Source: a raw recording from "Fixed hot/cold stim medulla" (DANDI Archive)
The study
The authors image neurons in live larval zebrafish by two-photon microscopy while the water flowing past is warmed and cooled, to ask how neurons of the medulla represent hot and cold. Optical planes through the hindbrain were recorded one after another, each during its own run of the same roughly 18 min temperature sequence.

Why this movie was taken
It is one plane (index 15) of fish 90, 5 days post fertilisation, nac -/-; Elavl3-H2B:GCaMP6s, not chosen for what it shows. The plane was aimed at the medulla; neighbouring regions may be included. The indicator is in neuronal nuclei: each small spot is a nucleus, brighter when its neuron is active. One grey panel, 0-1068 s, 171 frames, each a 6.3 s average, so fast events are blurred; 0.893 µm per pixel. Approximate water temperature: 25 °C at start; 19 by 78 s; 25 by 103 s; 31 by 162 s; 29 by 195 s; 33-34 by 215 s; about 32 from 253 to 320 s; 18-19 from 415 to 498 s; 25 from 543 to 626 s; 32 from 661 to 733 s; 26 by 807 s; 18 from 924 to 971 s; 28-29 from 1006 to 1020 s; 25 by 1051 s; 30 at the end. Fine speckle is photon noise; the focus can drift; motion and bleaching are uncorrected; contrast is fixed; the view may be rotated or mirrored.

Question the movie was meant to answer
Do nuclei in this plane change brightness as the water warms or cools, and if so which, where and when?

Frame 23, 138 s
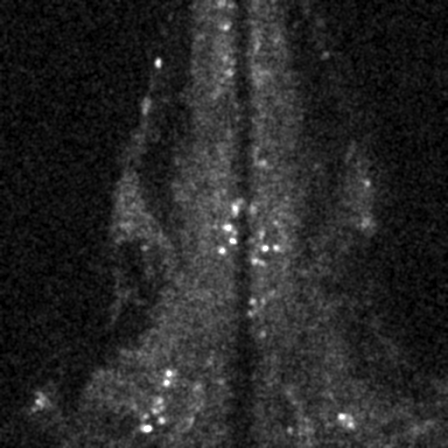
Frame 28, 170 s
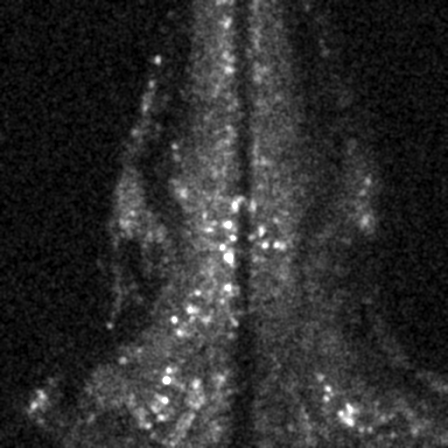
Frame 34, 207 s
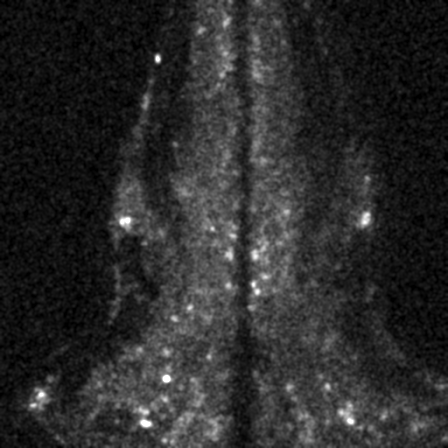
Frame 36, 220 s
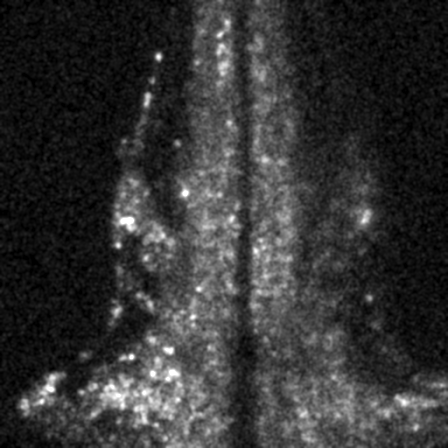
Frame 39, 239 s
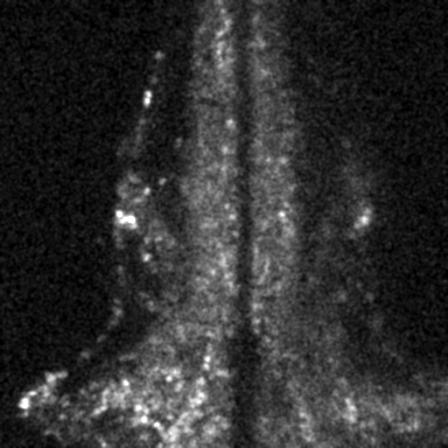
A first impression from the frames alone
Three flanking nuclei fire briefly at each rewarming out of cold, but not as a set on the climb from 25 to 32 °C. Seen: the same three-point arrangement lights at 107-126, about 528-572 and 993-1018 s, early in or at the end of each warming out of 18-19 °C. It is largely absent at 660-741 s during heating from a 25 °C baseline; one nucleus flashes alone near 635 s. Inference: these cells may report recovery from cold, or warming only when it starts from a cold baseline, rather than absolute warmth. A rebound after release of a cold-activated inhibition, or warm-sensitive channels whose threshold adapts to the holding temperature, would both give this. Plane displacement remains a confound because a similar plane position recurs after each cold period.

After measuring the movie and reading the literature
Flank neurons flash when cooled fish is rewarmed
In one larval zebrafish, three nerve cells in a cluster beside the hindbrain brighten together in 3 of 3 rewarmings of water from 18-19 °C, and were not seen brightening together in any of 4 later warmings that started at 24 °C or above, although the recorded plane had drifted away for much of two of those four.

The limit first: this single-plane recording cannot show that the cells ignore warming from 25 °C. Checked against the event frames, the same tissue is in view for 3 of 4 frames of the 24 to 31 °C climb and 3 of 3 of the last, incomplete one, but for only 3 of 6 of the 25 to 32 °C climb, 0 of 4 of the 29 to 33 °C climb and 0 of 11 at the 32 °C hold. Local matching is stricter still. The first reader's dark stretch at 660-741 s is seen but is not evidence of silence.

What is seen is firmer. In the left of two small clusters flanking the hindbrain, three nuclei brighten together in 3 of 3 rewarmings out of 18-19 °C, at 6 to 17 robust SD. Half-rise comes 26-61 s after rewarming begins. In the slowest rewarming the signal has largely gone by 577 s although the water stays at 25 °C. In the 24 to 31 °C frames with the plane in view, the nuclei are dark.

Displacement is not the likely cause of the flashes. For 8 of 8 event frames, the best-matching other frames show nucleus A dark, and an A-like nucleus responds in 3 of 3 rewarmings in plane 16, a separate run. A right-flank nucleus shares the time course here but is not found in plane 16. One more right-flank nucleus in plane 8 shows the pattern. The set of three repeats in 0 of 5 other movies, and neither other fish confirms it.

Other results go against a clean rewarming-only class. A flashes alone at 634 s during the 25 to 32 °C climb. Weaker rises occur in the 32 °C hold and, for A, once in cooling. Only B of the three passes the strict search. The C position in plane 16 is brightest at 29-33 °C.

Mechanism is untested. Every ignored warming begins about 11-70 s after an event, so refractoriness explains the selectivity as well as rebound or an adapting threshold does. No behaviour was recorded, so a secondary response to movement remains possible. Ganglion identity is inferred from position.

The record describes no such cells and no paper from this dandiset was found. The nearest opened work, PMC10310322, reports heating-rate, cold-excited and nonlinear temperature neurons but covered sensory ganglia poorly. The decisive test is a first warming step from 18, 22, 25 and 28 °C after long rest, with volumetric registration, a flow-only control and a ganglion marker.

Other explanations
For the selectivity: 1. Refractoriness or slow adaptation with no cold gate, about 0.3. For: all 4 ignored steps start about 11, 70, 55 and 34 s after an event. Against: A fires alone at 634 s, so A had recovered; B and C untested. 2. Plane drift hid firing in the 29-33 and most of the 25-32 °C steps, about 0.2. For: 0/4 and 3/6 frames in view. Against: 24-31 °C was mostly in view and dark. 3. Response band near 20-28 °C plus adaptation, about 0.1. For: half-rises at 24.6-28.1 °C. Against: 24-31 °C crosses much of that band with no joint firing.
For the flashes: 4. Secondary to movement, gulping, heart or flow at rewarming, about 0.15, compatible with neuronal activity. For: tissue shifts. Against: shifts also occur without firing. No behaviour trace, so it cannot be tested here. 5. Displacement alone, about 0.1. For: it recurs at rewarming and the neighbouring bright spot fades near frame 90. Against: checks. In fish 91 the matched frames stay bright, so the test can detect this. 6. Chance, unlikely: shifted windows never gave more than 1 strict spot per movie.

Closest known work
Nearest opened: PMC10310322 (passages read). Same: larval zebrafish, nuclear GCaMP6s, two-photon, neurons computing rate of heating, cold-excited and strongly nonlinear temperature neurons. Differs: random laser heat; it states sensory ganglia were not covered well, the trigeminal especially; no rewarming-only flank cells in the passages read. It cites Haesemeyer 2018, not opened. What is left as new: a few flank-cluster nuclei firing transiently at rewarming, in one fish.
PMC9946826 (opened, passages read): mouse cortex cells for cool and warm from a 32 °C adapted temperature. Differs: cortex, mammal; no warming from several baselines in the passages read.
PMC9725164 (abstract opening only): C. elegans AFD warming response depends on past cultivation temperature. Same: thermal history matters. Differs: worm, long-term memory.
PMC11839093 (abstract opening only): zebrafish posterior lateral line, optogenetic, no temperature.

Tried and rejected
Plane-proxy regression: few exact matches and possible contamination by activity, replaced by masked structure matching. Fish 91 as replicate: rejected, displaced frames bright outside event windows. Plane 6 candidates: dropped. Heating rate as cause: rates from the temperature table are about 0.25, 0.15, 0.34 °C/s when they fire and 0.25, 0.23, 0.20 °C/s in three of the ignored steps. Reading the dark 660-741 s stretch as silence: rejected after a check. Right-flank nucleus as a two-plane repeat: failed in plane 16. Projection and averaging: frames are single planes, not projections; 6.3 s averaging and 1.3 px smoothing blur timing and shape but cannot create separate spots recurring at the same sites. The choice of a single moving plane can create absences, which is why the selectivity claim is narrowed. Bleaching cannot give recurring peaks of similar size.

